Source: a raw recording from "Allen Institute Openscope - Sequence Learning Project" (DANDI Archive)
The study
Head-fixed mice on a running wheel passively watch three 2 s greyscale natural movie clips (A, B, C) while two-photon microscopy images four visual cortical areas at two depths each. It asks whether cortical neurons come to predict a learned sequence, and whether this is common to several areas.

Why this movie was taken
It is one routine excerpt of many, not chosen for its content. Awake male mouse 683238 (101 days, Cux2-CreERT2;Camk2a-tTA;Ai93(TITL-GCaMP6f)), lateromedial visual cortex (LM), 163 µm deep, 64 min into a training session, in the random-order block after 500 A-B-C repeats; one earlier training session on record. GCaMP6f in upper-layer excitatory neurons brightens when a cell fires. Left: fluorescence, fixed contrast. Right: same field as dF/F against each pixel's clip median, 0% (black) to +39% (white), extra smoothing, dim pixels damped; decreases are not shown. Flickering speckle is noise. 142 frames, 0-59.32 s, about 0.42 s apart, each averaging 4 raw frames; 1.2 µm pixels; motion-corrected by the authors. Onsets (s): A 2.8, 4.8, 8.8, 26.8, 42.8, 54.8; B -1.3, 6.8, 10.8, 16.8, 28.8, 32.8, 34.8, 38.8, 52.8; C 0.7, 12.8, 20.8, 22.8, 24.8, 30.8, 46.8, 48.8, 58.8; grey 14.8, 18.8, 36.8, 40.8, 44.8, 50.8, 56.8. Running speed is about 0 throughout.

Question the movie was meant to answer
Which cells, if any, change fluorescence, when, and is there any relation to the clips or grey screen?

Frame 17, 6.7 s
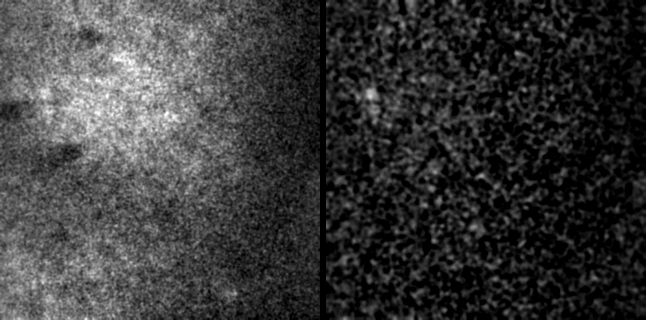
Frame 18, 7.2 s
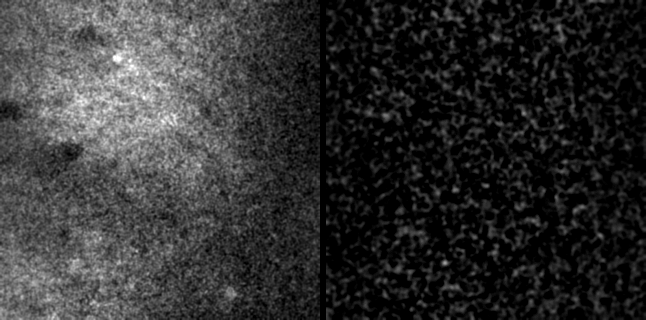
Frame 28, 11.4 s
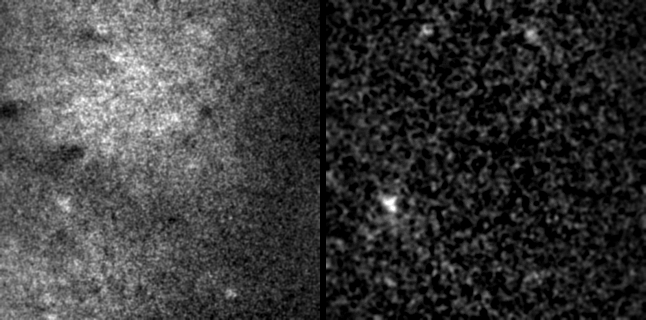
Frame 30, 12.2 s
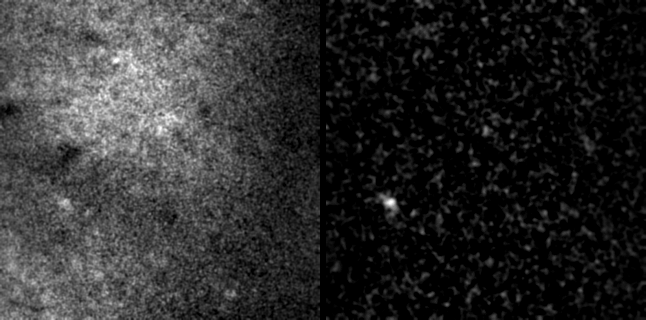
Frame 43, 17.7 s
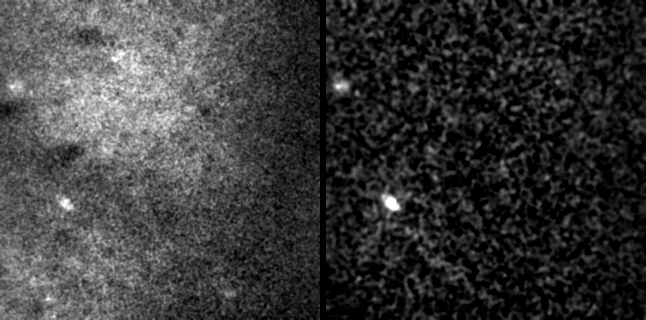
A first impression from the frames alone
Neuron firing near the end of the 2 s interval, in grey and probably once at the end of clip A. Frames: this neuron is bright 1.4-1.9 s into four of the last five greys (38.7, 46.3-46.7, 52.2-52.6, 58.5 s), after B, A, C and A and before B, C, B and C. The weaker soma-sized source at 6.7 s, 1.9 s into A, lies at the same site in the sheets, a match the notes did not make. Inference: if it is the same cell, firing is not exclusive to grey, and a pure delayed offset or omission response fits less well than timing of the fixed 2 s interval after 500 regular repeats. Slow release from inhibition and spontaneous bursting remain possible. It missed three of seven greys and most clip ends, and the last three greys are 6 s apart, which is also the A-B-C period.

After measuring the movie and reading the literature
A neuron firing late in blank-screen periods
In one minute of recording, one visual-cortex neuron in an awake mouse lit up late in four of seven 2-second blank-screen periods and once near the end of 23 film-clip showings, but in a recording two days later the same cell lit up in three of eight showings of clip A and in none of three blank periods.

What cannot be settled comes first. This minute holds seven greys, all 2 s long and none successive. Elapsed time since a clip and time to the next one are inseparable, and no usable pre-training recording exists. Learning and mechanism are untested, and the same-cell check two days later did not repeat the finding.

The observation itself holds. One soma-sized source has five clear events: late in 4 of 7 greys and late in 1 of 23 clips, P=0.006. The A event is weaker and 1.6 px off with brighter surroundings, so its identity is probable. None of 266 quiet sites gives such a signal, and the frames are stable and in focus.

The cell was picked from 33 active ones. Corrected for that, the late-grey bias has P=0.007 if late grey is the question, P=0.018 for grey at either phase, and P=0.069 if any stimulus would have counted. Phase locking alone is P=0.053. The three large bursts, about 6 s apart, meet greys exactly 6 s apart. Without them one clear event and two small bumps remain. A 59 s excerpt of a 20 min block could produce this by selection; the display and averaging could not, beyond 0.4 s timing blur.

In the same mouse two days later the field registers well (r=0.92) and the mapped cell fires in 3 of 8 A's and 0 of 3 greys. Of nine other selective cells, seven keep their preferred stimulus and two have no events above threshold, so the mapping is sound. Three greys are too few to prove a change (P=0.17). The day before is too dim.

The first reader was right that firing is not exclusive to grey and that a prompt offset response fits poorly. Its preferred idea, timing of the fixed interval, is not supported: clips end on the same schedule, yet only 1 of 23 has an event. Recovery from suppression is also not shown, since quiet fluorescence is no lower in clips than in early grey. I give 45% to a real, unreliable late-grey preference of unknown cause, 38% to chance alignment of sparse bursts and 8% to learned timing (judgement).

The nearest paper opened, PMC13496207, describes ramp-up cells in passive and naive mice; PMC10849505 and PMC12094227 describe related ramps. What is new is only one LM cell with natural clips and discrete bursts. The record reports nothing like it and no source paper was found. The full random block for this ROI would decide whether the bias is real; greys of varied length would be needed for its cause.

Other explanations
1. Sparse spontaneous or state-related bursting that coincides with greys, about 38%. For: bursts 5.9-6.3 s apart, greys exactly 6 s apart; search-wide P=0.069; 0 of 3 later; running is zero and pupil unknown. Against: grey-only corrected P=0.018; 1 of 23 clips.
2. Learned timing of the 2 s interval or expectation of the next clip, about 8%. For: onset phase 1.4-1.9 s after 500 regular repeats. Against: 1 of 23 clip ends; 0 of 3 greys after more training; no naive comparison usable.
3. Prompt OFF or omission response, under 4%: no onset before 1.37 s of grey.
4. Own 6 s (A-B-C period) rhythm, about 3%: only three bursts; earlier gaps 32 and 7.6 s.
5. Motion, focus, neuropil or neighbour, about 2% for the strong events.
The change two days later may be a real change of preference or sampling: 0 of 3 has P=0.08 at a true rate of 4/7, and 4/7 against 0/3 gives Fisher P=0.17.

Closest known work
Nearest: PMC13496207 (opened, passages): passive mice, layer 2/3 excitatory, VIP and SST cells in medial visual cortex and PPC; ramp-up before the next stimulus in grey intervals of 0.5-2.5 s, present in naive mice, read as intrinsic timing, not prediction. Same: late firing in grey intervals. Differs: many cells, 0.2 s audiovisual stimuli, smooth trial-averaged ramps, varied intervals, other areas. Left as new: one LM cell, 2 s natural clips, discrete bursts; a small increment.
PMC10849505 (opened, passages): V1 layer 2/3 subpopulation ramps to the end of an 800 ms grey, present at baseline, not significantly changed by training. Differs: V1, gratings.
PMC12094227 (opened, passages): Allen data, visual cortex spiking ramps between images and through omissions without locking to the omitted time. Differs: change-detection task, 250 ms images.
PMC8397750 (opened, passages): V1 movie episodes stable in time, unstable in gain across weeks. Differs: movie-driven firing.
PMC8397766 (abstract only): drift of V1 responses to movies.

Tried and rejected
- Signal at the end of every 2 s interval: 1 of 23 clips against 4 of 7 greys.
- Suppression by clips then rebound: no lower baseline in clips than early grey.
- Population-wide late-grey firing: grey onsets by half second 8/3/4/2.
- Cell is exceptional in its strength of stimulus preference: no; 10 of 33 cells (the target included) reach its rank score or more in some stimulus/phase bin.
- Motion, focus, global brightening: ordinary at the event frames.
- Grey repeat the day before: the 34.92 s blip has a faint footprint and 0 of 334 quiet sites reach 5.4 MAD, but the movie is dim and registration weaker (r=0.80).
- Neighbour contamination two days later: partly coactive neighbour about 22 px away (r=0.47), separate footprint.
- Processing: dF/F against the clip median cannot create local bursts, and the trace comes from the fluorescence panel. Averaging 4 frames blurs onset by 0.4 s. Excerpting could create the bias: 59 s of a 20 min block, 7 greys.

